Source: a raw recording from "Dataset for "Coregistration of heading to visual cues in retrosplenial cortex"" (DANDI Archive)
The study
The authors image calcium activity in posterior dysgranular retrosplenial cortex of awake, head-fixed mice in a round, air-floated chamber with visual cues on its wall. They record local excitatory neurons, or axons from the anterodorsal thalamus or higher visual areas, to ask how this cortex relates the sense of heading to visual landmarks.

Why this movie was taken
It is one of many recordings of anterodorsal thalamic axons, made to sample the signals this input carries while heading changes. Female mouse SKKS093; GCaMP virus injected in the thalamic nucleus (file: AAV-Syn-GCaMP6s; genotype field TITL-GCaMP6s). Stray labelled cell bodies or dendrites may show. A motor turns wall and floor around the mouse (first rotation block, lit according to protocol). Heading relative to the chamber starts at 345° and advances about 19°/s; full turns end at 18.8, 37.6 and 56.1 s. Cue positions are not recorded. Left: two-photon fluorescence, fixed contrast. Right: dF/F against each pixel's 25th percentile in the clip, -26.6% (black) to +374.9% (white). Pixels 1.09 µm; 150 frames, 0-59.6 s, each averaging 4 raw frames (first 600 of 7550; timed at 10 frames/s as in the paper, though the file states about 20). Sideways motion was corrected; focus shifts remain. The clip was not chosen for content.

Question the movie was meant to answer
Does calcium activity in the labelled axons vary with heading as the chamber turns, and if so, where and when?

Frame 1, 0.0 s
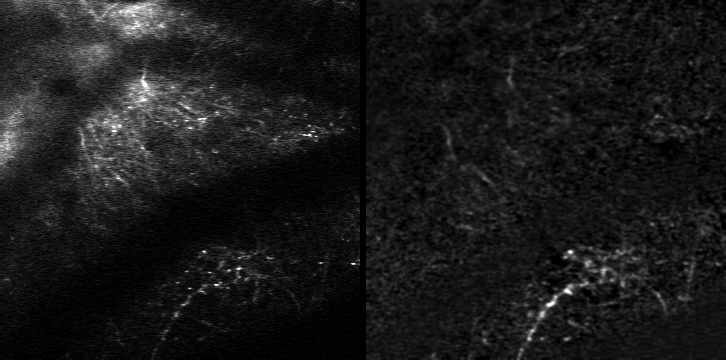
Axons from the anterodorsal thalamus end in retrosplenial cortex, carrying head-direction signals to local neurons. In freely moving rodents, each head-direction cell fires mainly around one preferred heading, and a ring-like network spanning several brain areas keeps the population consistent, updated by vestibular and motor signals and anchored by landmarks. Here the head is fixed while wall and floor turn, so the vestibular system should report no rotation; visual cues, perhaps with the moving floor, must shift the heading signal. Spikes open calcium channels in axons and boutons, and GCaMP reports that calcium rise with a decay of about a second, so activity should trail heading somewhat.

The labelled fibres form a dense, fine mesh with bright puncta, probably boutons, and a sparser arbor across a dark band that is probably the shadow of a surface vessel. At heading 345°, one long beaded process in the sparser arbor and its neighbouring branches stand well above their own baselines, while a few thin segments in the dense mesh are weakly raised and most of it is quiet. The beaded process may be an axon firing near its preferred heading, but a spontaneous burst or focus shift could look similar. Tuning predicts that it returns near 18.8, 37.6 and 56.1 s.

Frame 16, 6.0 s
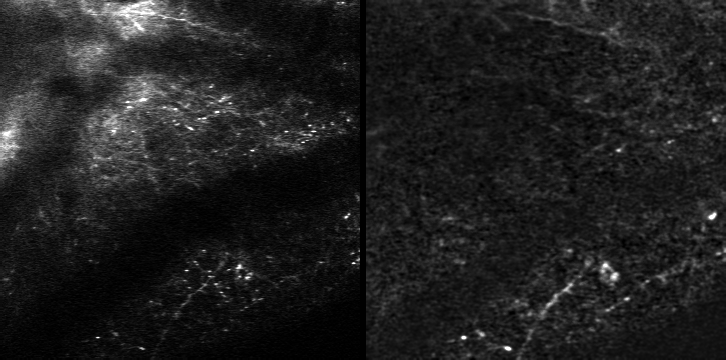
As heading turns from 345° to about 100°, activity appears to pass from one set of fibres to others, the order expected if axons with different preferred headings take turns firing. The first beaded process fades gradually but is still above baseline at 6 s, far longer than GCaMP's decay after one brief burst. Head-direction tuning is often about 90° wide, nearly 5 s at this speed, so a broad response is possible. Two boutons near its end strengthen from 2 s and are brightest near 4.8 s (about 75°). Separate boutons rise from about 3 s, and a second beaded process lights along its length by 4 s, then weakens by 6 s, most like a firing episode.

Focus shift remains a serious alternative: in the dense mesh, segments vanish while a long thin fibre and other puncta appear and persist, as if the imaging plane moved. Return at the same heading on the next turn would favour tuning.

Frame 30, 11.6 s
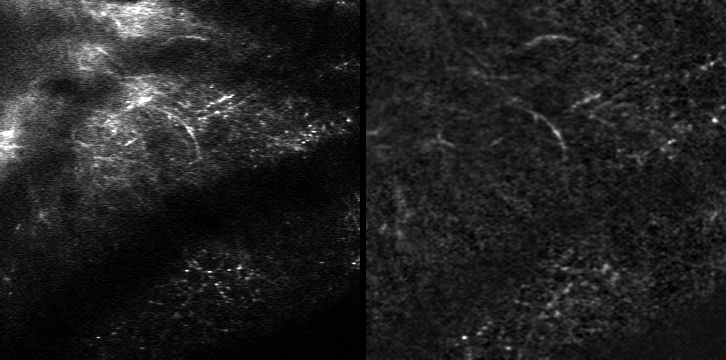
Activity seems to pass from the sparser arbor to the dense mesh as heading goes from about 100° to 207°, as expected if differently tuned axons take turns. In the arbor, the bouton cluster and second beaded process fade by about 8 s, and the first process keeps dimming. A short row of boutons in the mesh emerges near 6.8 s, is strong by 8 s (about 136°) and stays raised. A beaded fibre farther out joins it, and boutons bordering the vessel shadow peak near 9.6 s (about 167°), then weaken. These gradual, seconds-long rises in fixed places look most like calcium from sustained firing, though one pass cannot establish tuning.

At 11.6 s (about 206°) the bouton pair near the first process brightens again, more weakly. A second rise so far from 75° is not what narrow tuning predicts. Smooth curved fibres appear abruptly in the mesh at the same time. A focus shift could show them, but the resting texture of mesh and arbor does not jump, so a brief calcium event in stray neurons' dendrites is at least as likely. Either way, they should not be counted as newly firing axons.

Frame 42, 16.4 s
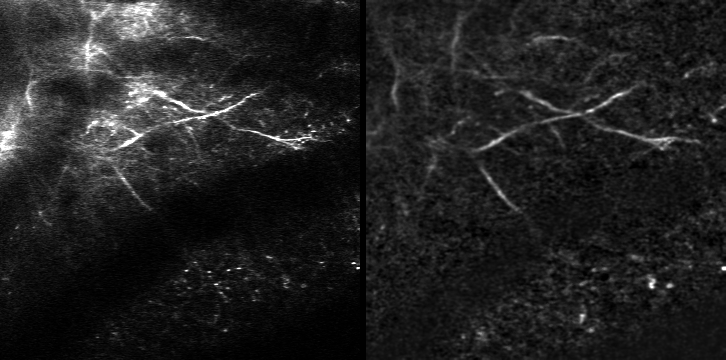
The strongest signal as heading goes from about 207° to 299° comes from long, smooth, crossing processes in the mesh, whose thick, unbeaded look suggests dendrites of stray labelled neurons rather than thalamic axons. They partly appear at 12.4 s, a different set shows by 13.2 s, most fade by 14.8 s, and several stand out together at 16.4 s. The resting texture around them stays steady at those moments, so separate dendritic calcium events probably explain most of this, though slow drift in depth could alter which parts are visible.

Better candidates for thalamic firing are a few boutons in the sparser arbor that rise within about a second, are bright at 15.6 s (about 284°) and stay raised at 16.4 s. They rise before the smooth processes surge, so that surge does not explain them. Another bouton at the arbor's edge has been strong since about 12.8 s (229°). The first beaded process has nearly faded; its predicted return is still ahead, near 18.8 s.

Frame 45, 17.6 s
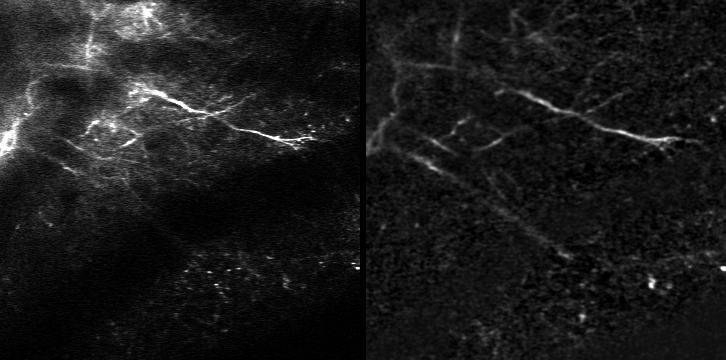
Labelled dendrites probably carry separate calcium events as heading goes from about 299° to 323°. Of the two crossing processes in the dense mesh, one brightens along its length by 16.8 s and stays near its peak, while the other has lost roughly two-thirds of its signal by 17.6 s. That fade runs along most of its path at a speed suiting GCaMP decay, and the surrounding texture stays steady. Its middle dims more than one end, so a slight tilt out of focus may add to it. Toward the vessel shadow, one smooth segment also fades as a longer fibre emerges beside it, and other fibres appear near the mesh edge from 16.8 s, perhaps further dendrites.

In the sparser arbor, one bouton pair stays raised through these changes while another bouton weakens, still compatible with differently timed thalamic activity. The first beaded process has not visibly returned by 323°, but heading has yet to reach 345°.

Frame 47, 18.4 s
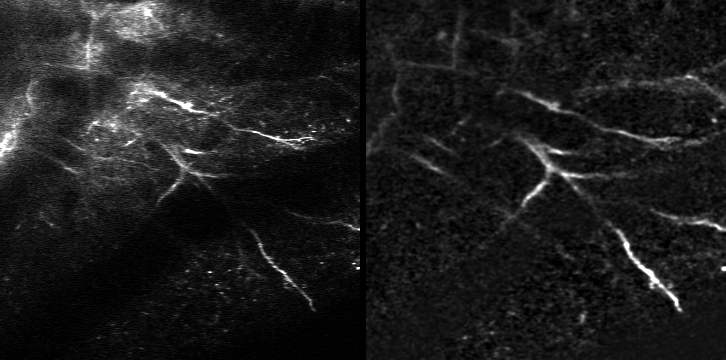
A branched, labelled process lights up in under a second as heading goes from about 323° to 338°. It is absent at 17.6 s and faint at 18.0 s. By 18.4 s it is strong, joining several limbs at the vessel shadow's edge to a long process in the sparser arbor. All its limbs rise together, as one cell's calcium event would make them, and GCaMP6s can rise this fast. The resting texture of the arbor does not change, which favours calcium there; texture in the mesh does shift and the long smooth process there weakens, so a small focus change may contribute in the mesh.

The thick, radiating limbs suggest a stray neuron's dendrite rather than a thalamic axon. The raised pair beside it, treated earlier as boutons, may be spines, but it was bright before the shaft lit and does not jump with it.

The arbor segment is not the first beaded process returning near 345°: it runs through a different part of the arbor, tens of micrometres away. The predicted return has not appeared by 338°.

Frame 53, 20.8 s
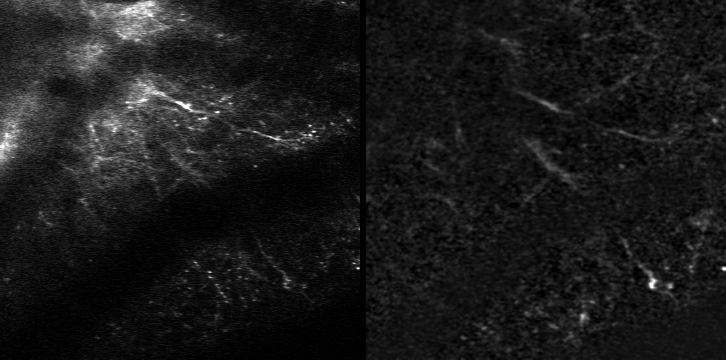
The labelled branched process reaches its strongest around 338–345° (18.4–18.8 s), then loses signal over about 2 s as heading reaches roughly 25°. Its limbs, trunk and arbor segment fall roughly in parallel, to about a quarter to a half of peak by 20.0 s, so most of the loss is probably GCaMP decaying after one dendritic calcium event. The faint link beneath the vessel shadow and one side limb drop out first, while the trunk lingers as a broad, blurred streak, so a little drift in depth may be added as arbor puncta sharpen.

The pair beside the arbor shaft stays bright as the shaft fades, which weakens my suggestion of spines sharing its calcium event; thalamic boutons, or spines at another depth, are possible. A beaded row nearby also emerges from about 19.6 s.

The first beaded axon does not return at 345°, as tuning predicted. This pair is also not the one that peaked near 75°, which lies about 55 µm away, so it makes no prediction for that heading.

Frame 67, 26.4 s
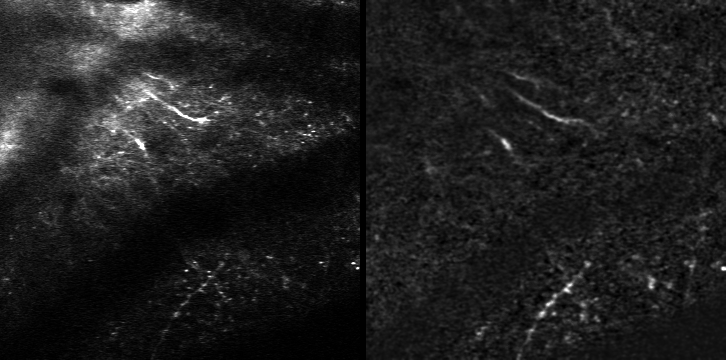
A thalamic axon becomes active again in the sparser arbor as heading goes from about 25° to 132°. The first beaded process, which was raised at 0 s, begins to rise at about 21.6 s (40°), is strong along the same path by 22.8 s (about 63°) and is still near its peak at 26.4 s. Its beads return in the same places while the resting texture around them stays steady, favouring calcium from renewed firing. The heading fits poorly: on the first turn it was already strong at 345° and fading by 75°.

The two boutons near its end, which peaked near 75° on the first turn, flash at 22.4 s (about 55°) and fade within about 2 s, a return at a similar heading. The other pair, raised since 284°, dips by 23.2 s and recovers at 24.0–25.6 s (about 86–116°). It has stayed up across more than 200° of heading, too broad for narrow tuning.

Smooth processes near the mesh edge and beneath the vessel shadow appear around 22.4–22.8 s and mostly fade by 24.4 s, while others strengthen deeper in the mesh, probably further dendritic events.

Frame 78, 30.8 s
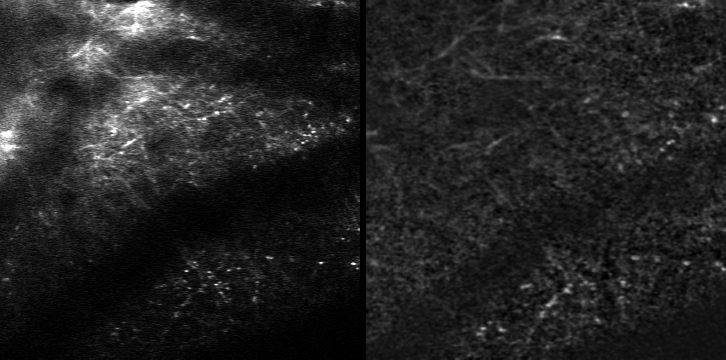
Calcium in the first beaded axon stays raised until about 28.0 s (162°), then declines slowly and is still above half its peak at 30.8 s (216°). It has been up for about 9 s, or some 170° of heading, so its response is far too broad for one narrowly tuned head-direction cell, unless slow calcium clearance smears it.

By 26.8–27.2 s (about 140–147°) a strong process spans the vessel shadow and meets the beaded one, while two large puncta and angled segments light in the mesh. They rise within about a second and dim together over 2–3 s with little change in surrounding mesh or arbor texture, as one dendritic calcium event would. Its path differs from the branched process seen near 345°.

Boutons in the mesh near the shadow brighten again from about 27–29 s and stay raised at 30.8 s. They are the same ones that peaked near 167°, so they are better candidates for tuned axons, although on the first turn they began to rise as early as 90°. Long smooth fibres appear in the far mesh by 30.0 s (about 199°), near the heading at which curved fibres appeared at 11.6 s; activity or depth may partly repeat.

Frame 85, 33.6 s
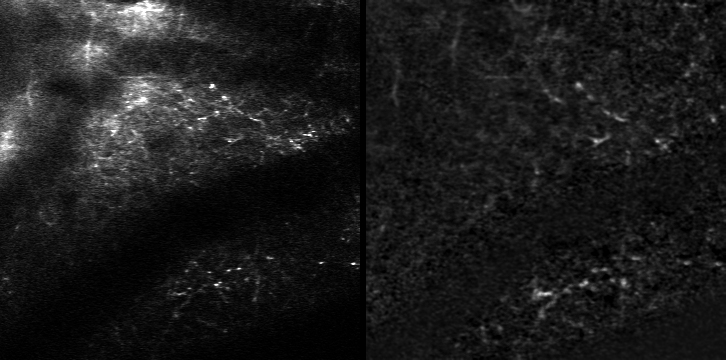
A thalamic axon in the dense mesh probably becomes active as heading goes from about 216° to 270°. Two boutons and a short segment in line with them emerge by 32.0 s (about 239°), strengthen together through 33.2 s (about 262°) and remain raised at 33.6 s. This gradual, shared rise along one path fits calcium from sustained firing, though a fibre drifting into focus could look similar.

Other changes are hard to assign: a curved fibre nearby shows at 32.0 s and is gone by 33.2 s, two long smooth processes in the far mesh emerge by 32.8 s as others fade, and a forked segment appears abruptly at 33.6 s. Depth drift may contribute.

In the arbor, the first beaded axon keeps fading. A row of beads arching from its upper part, also raised at 0 s, strengthens from about 30.8 s and stays up, perhaps a branch or another axon. A short segment beside the beaded axon appears abruptly at 33.6 s and is the brightest point there; it is a new signal, not the axon's end recovering. The boutons that rose at 284° should return near 34.4 s if tuned.

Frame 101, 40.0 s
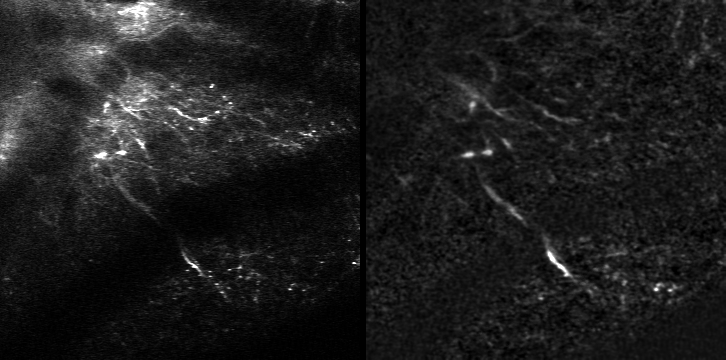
The strongest signal, a process spanning the vessel shadow into the arbor and probably belonging to a stray neuron, returns at an unrelated heading. It is missing at 38.8 s and bright by 39.6–40.0 s (about 25–33°), along the same path and with the same two large mesh puncta as near 147° on the second turn. The puncta are probably part of the same cell. The jump within about half a second, with little change in surrounding texture, favours a dendritic calcium event over a depth shift, and its timing argues against heading tuning. The different branched process seen at 345° does not return near 37.6 s.

Depth motion best explains the forked mesh segments from 34.8 to 38.0 s: the visible part slides along their paths, as tilted fibres would crossing focus.

Two arbor bouton groups rise together at 37.2–37.6 s (about 340–347°). One is the pair that peaked near 75° and flashed near 55°, so it has now fired once around each full turn within about 90° of heading, besides a weaker rise near 214°. It falls by more than half by 40.0 s while its neighbour persists, so they may be different axons. The return predicted for 284° is not clear at 34.8 s. The mesh axon active near 262° mostly fades by 38.0 s, a tuning-like duration still needing repetition.

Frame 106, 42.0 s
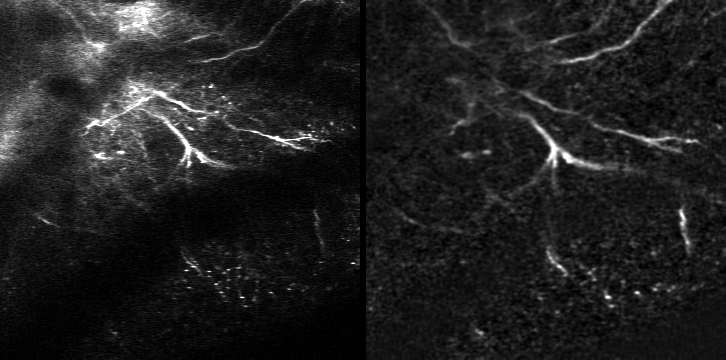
Several labelled processes, most likely a stray neuron's dendrites, appear as heading goes from about 33° to 73°. One with radiating limbs at the vessel shadow's edge is faint at 41.6 s, then strengthens sharply along the same path by 42.0 s. GCaMP6s could rise this fast during a dendritic calcium event. But long fibres across the mesh and a segment beyond the shadow strengthen almost together, while fine boutons and haze in the mesh lose definition. A depth shift probably brings much of this into focus, perhaps with real calcium activity. The long mesh process follows the path of the one that was bright near 323° on the first turn, so its heading does not repeat.

The earlier spanning process fades unevenly: its trunk is lost beneath the shadow while its arbor segment dims but remains. The first beaded axon does not return near 40–63°, where it rose on the second turn, weakening tuning there.

A few arbor boutons emerge by 40.8 s (about 49°) and persist, probably thalamic firing. They lie over 30 µm from the pair that peaked near 75° on the first turn, so they are not its return.

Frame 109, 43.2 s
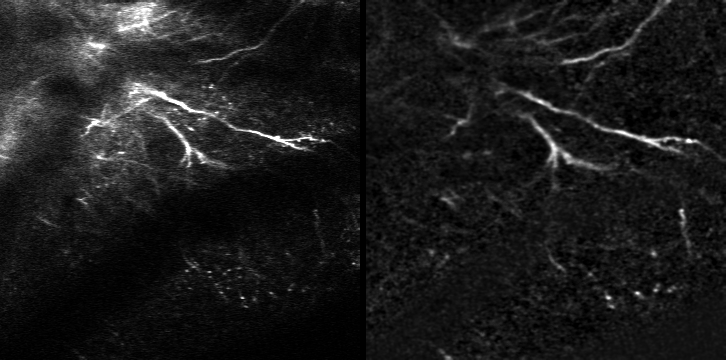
The labelled processes, probably dendrites, part ways as heading goes from about 73° to 96°, so they are not all following one calcium event. The long process across the mesh, broken by a gap at 42.0 s, is continuous and stronger by 42.4 s and stays strong. The radiating process instead dims over about a second after 42.4 s, its thin side limb nearly lost while the trunk and fork remain. That fade suits GCaMP decay, and the other rise could be a separate event, but the filled gap is also what a tilted fibre entering focus would show. A faint fibre emerging nearby, and segments beneath and beyond the shadow weakening, suggest depth is still drifting.

The thalamic bouton candidates in the arbor stay raised through 75–96° without a clear peak there. They outlast the fading dendrite-like segment beside them, which favours separate axonal activity, but such steady signal adds little evidence for heading tuning.

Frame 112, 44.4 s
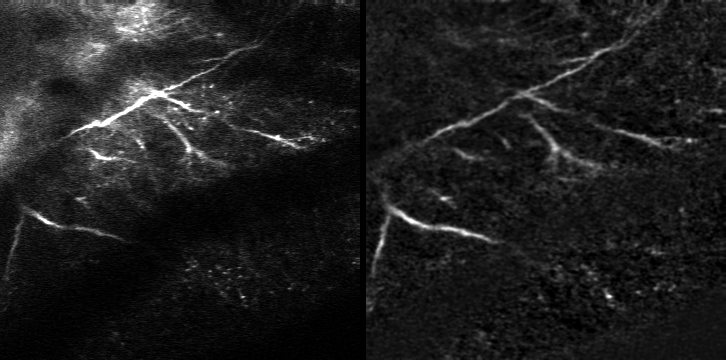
Two far-apart labelled processes, probably dendrites of stray neurons, light up together as heading goes from about 96° to 120°. A straight process crossing the mesh and a forked one at the edge of the vessel shadow both emerge faintly at 43.6 s, are strong by 44.0 s and persist at 44.4 s. Their shared rise within a second, while the resting texture of the mesh stays steady, suits one calcium event in a single cell or in two cells with common input; tissue moving in depth could add to it. The earlier long mesh process dims most in its middle, reopening a gap while its far end remains, as a tilted fibre leaving focus would. The radiating process fades more evenly, still compatible with GCaMP decay.

In the arbor, a bouton row strengthens to 44.0 s (about 112°), then dims abruptly to mainly one pair at 44.4 s, as a beaded fibre nearby also vanishes. The whole arbor's texture changes at that moment, so defocus probably accounts for the drop, and it cannot be read as the end of thalamic firing.

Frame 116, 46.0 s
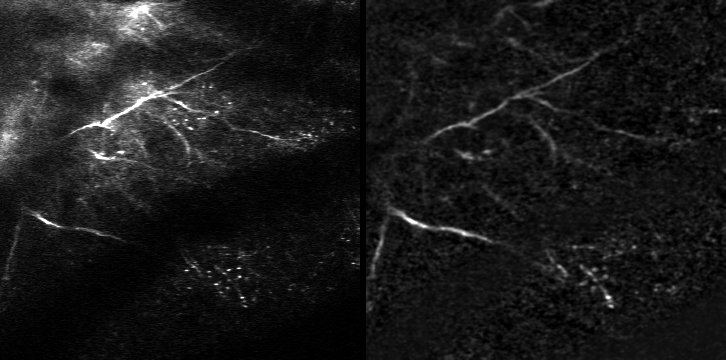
The thalamic bouton row in the sparser arbor regains definition as heading goes from about 120° to 150°. Only one or two boutons stand out at 44.4 s; neighbours rejoin from 45.2 s (about 135°), and by 46.0 s they form a beaded row with a second short row beside it. The same boutons have been raised since 41 s, so this is continued activity seen again after a brief defocus rather than a new onset. The row lies apart from the first beaded axon and is not its return at a similar heading. Signal lasting from about 50° to 150° is already broad for one head-direction cell.

The straight mesh process and the forked one dim together, as expected after a shared calcium event with GCaMP decay; the forked one's strongest limb merely lasts longer. The radiating process loses a side limb before its trunk, and faint fibres emerge in the far mesh, so depth drift may continue.

Two puncta reappear in the mesh at 46.0 s together with the arbor end of the spanning process. They are the pair that accompanied it at 40.0 s, so the same stray neuron is probably active again.

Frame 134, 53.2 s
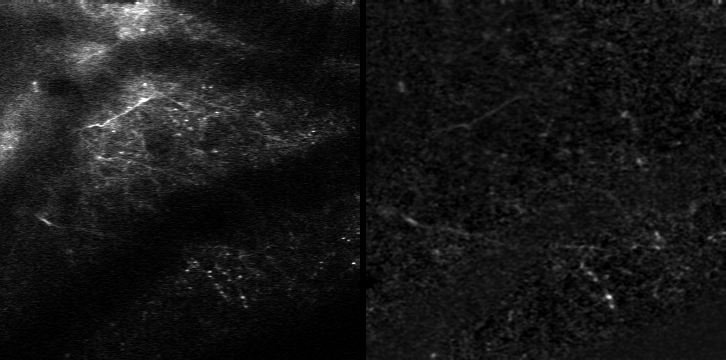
The labelled dendrites fire a second shared event, then go quiet, as heading goes from about 150° to 290°. The straight mesh process and the forked process decay together to about 48.0 s (190°), then both rebound within a second, peaking near 49.2 s (about 213°) before fading to traces by 53.2 s. The segments aligned beneath the vessel shadow and in the arbor, with their two mesh puncta, rise first at about 46.4 s and again with the others at 48.4–48.8 s. Repeated joint rises with steady surrounding texture, each followed by decay over a few seconds, look like calcium events in one neuron or in neurons sharing input. The puncta nearly vanish by 52.0 s with the rest.

The thalamic arbor's beaded row thins to a few boutons, one still bright at 53.2 s; spanning about 50–290°, it is too broad for narrow tuning. Small mesh boutons emerge by 52.0 s (about 267°) and persist. They do not lie on the row that was active near 262° last turn, so they are not its return.

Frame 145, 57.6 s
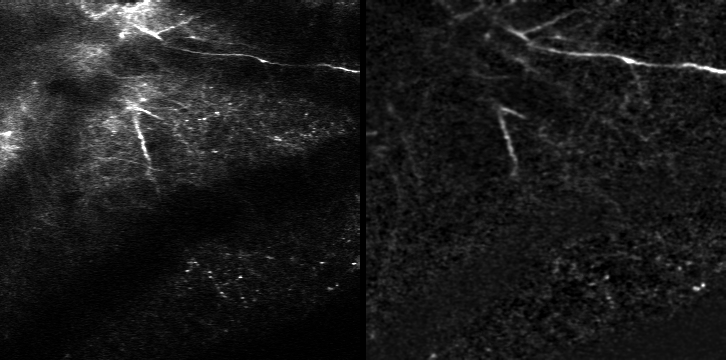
The labelled processes are nearly quiet until about 344° (56.0 s), then several, probably dendrites of stray neurons, brighten sharply by about 16° (57.6 s). A long process beyond the mesh is faint at 56.8 s and strong along the same path by 57.6 s, with limbs at one end and a fine side branch leaving a swelling. GCaMP6s could rise this fast in a dendritic calcium event. But a forked mesh process and scattered fibres emerge at almost the same time, as texture changes across the mesh, so a depth shift probably contributes.

The thalamic arbor offers little support for tuning near 345°: its first beaded process does not return around 56.1 s, though the arbor's texture now differs from the first turn, so it may lie out of focus. Its bright bouton, raised since about 49° on this turn, weakens slowly and is faint by 57.6 s. A separate bouton pair farther along the arbor emerges by 56.8 s and strengthens, perhaps another axon firing. The mesh boutons that rose near 267° fade by 54.8 s (about 320°), and puncta reappear nearby at 56.0 s.

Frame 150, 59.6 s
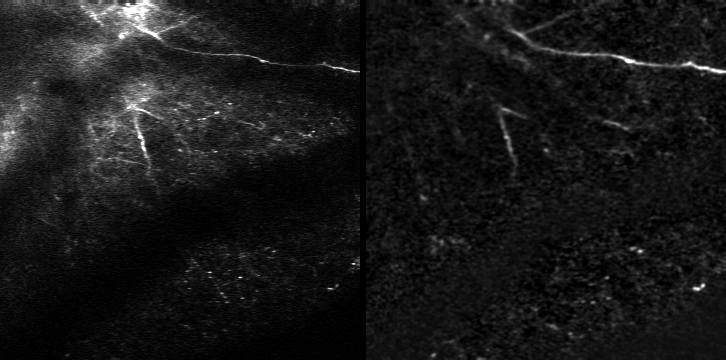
The long dendrite-like process beyond the mesh keeps a strong signal as heading goes from about 16° to 54°, peaking near 58.4 s and then declining slightly, so calcium stays raised or the fibre lies steadily in focus. Its fine side branch comes and goes, then is lost by 59.6 s, while the forked mesh process peaks at the same time and dims somewhat faster along its length, as GCaMP decay would. One shared event remains possible. A thin mesh fibre is faint at 58.8 s, longer at 59.2 s, then reduced to a short, brighter segment. That shifting visible portion suggests a tilted fibre crossing focus, so depth drift continues.

In the thalamic arbor, the bouton pair stays bright, while other boutons appear at 59.2 s (about 47°) and are brighter at 59.6 s. They lie more than 50 µm from those that emerged near 49° last turn, so they are not a return. The pair near the first axon's end, which fired near 74°, 55° and 347° on earlier passes, stays quiet on this one. Over three turns, the axons probably show calcium activity, but no axon clearly repeats a narrow response to heading.

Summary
Thalamic axons carry heading signals to retrosplenial neurons. Spikes admit calcium into their boutons, and GCaMP reports it. With the head fixed, cues and moving floor, rather than vestibular input, should shift the heading signal. In rotated rats, landmarks kept preferred directions stable while vestibular input probably maintained direction-specific firing [PMC9770022], so tuning here could be weak.

At 0 s (345°) a beaded axon in the sparser arbor was raised, fading over about 17 s. It rose again at 21.6–22.8 s (40–63°), faded over more than 10 s, and was not seen on the third turn. A bouton pair near its end rose at 2.0, 11.6, 22.4 and 37.6 s. Other arbor boutons were raised at 15.6–27 s and 40.8–56 s. Mesh boutons beside the vessel shadow were raised from 5.6 s and again near 27–32 s, and a separate row at 32.0–33.6 s.

From 11.6 s, smooth, branched processes, probably stray neurons' dendrites, gave much of the strongest signal: a crossing process at 16.8 s, a branched one at 18.8 s, a spanning one at 27.2 and 40.0 s, several at 42.0–49.2 s and a long one at 57.6–59.6 s. Most rose within a second and many faded in parallel over seconds, as calcium events would. Resting texture jumped near 42.0 and 57.2 s, so focus shifts contributed there; slower drift ran throughout.

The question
The movie answers only partly: some axons probably show changing calcium, but tuning to heading is not established. The best candidates are the arbor bouton pair, which peaked at about 74°, 55° and 347° on successive passes, and the mesh boutons beside the shadow, raised around 90–200° on the first turn and 150–230° on the second. The pair also rose near 214° and stayed quiet on the last pass.

Against tuning, the beaded axon was strong at 345° on the first turn but only from about 50° on the second. Boutons active near 262° and 49° did not return; those seen later at similar headings lay elsewhere. Across several hundred bright points, signals at matched headings were no more alike between turns than at mismatched ones. Tuning in about half of them would have shown, but tuning in a minority could be missed. Because focus changed by the third turn, absences there are weak evidence, and the uncertain frame rate, which would alter every heading assigned here, limits the conclusion.

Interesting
1. Dendrite-like processes fired at unrelated headings. The spanning one lit at about 147°, 25°, 158° and 205°. The straight and forked ones rose together twice, at 43.6–44.0 and 48.4–48.8 s, though far apart. They may be one neuron or neurons sharing input. Confidence is moderate for calcium events, low for the wiring. Fast volumetric imaging of sparsely labelled neurons, with a structural marker, would test it.

2. The beaded axon rose in about a second but faded over ten or more, far longer than GCaMP6s's decay of about half a second after one spike [PMC6664352]. It could reflect slowly declining firing, slow calcium clearance or drift. Either of the first two would smear a heading response across much of a turn. Confidence is moderate that firing contributes, low for the cause. Stopping the chamber mid-turn, with a calcium-independent red label, would separate these.

3. Neighbouring arbor bouton groups rose together at 37.6 s, then parted, one falling by more than half by 40.0 s as the other persisted. They may belong to different axons or, less likely, have locally regulated calcium. Confidence is low. Tracing them in a depth stack would tell.

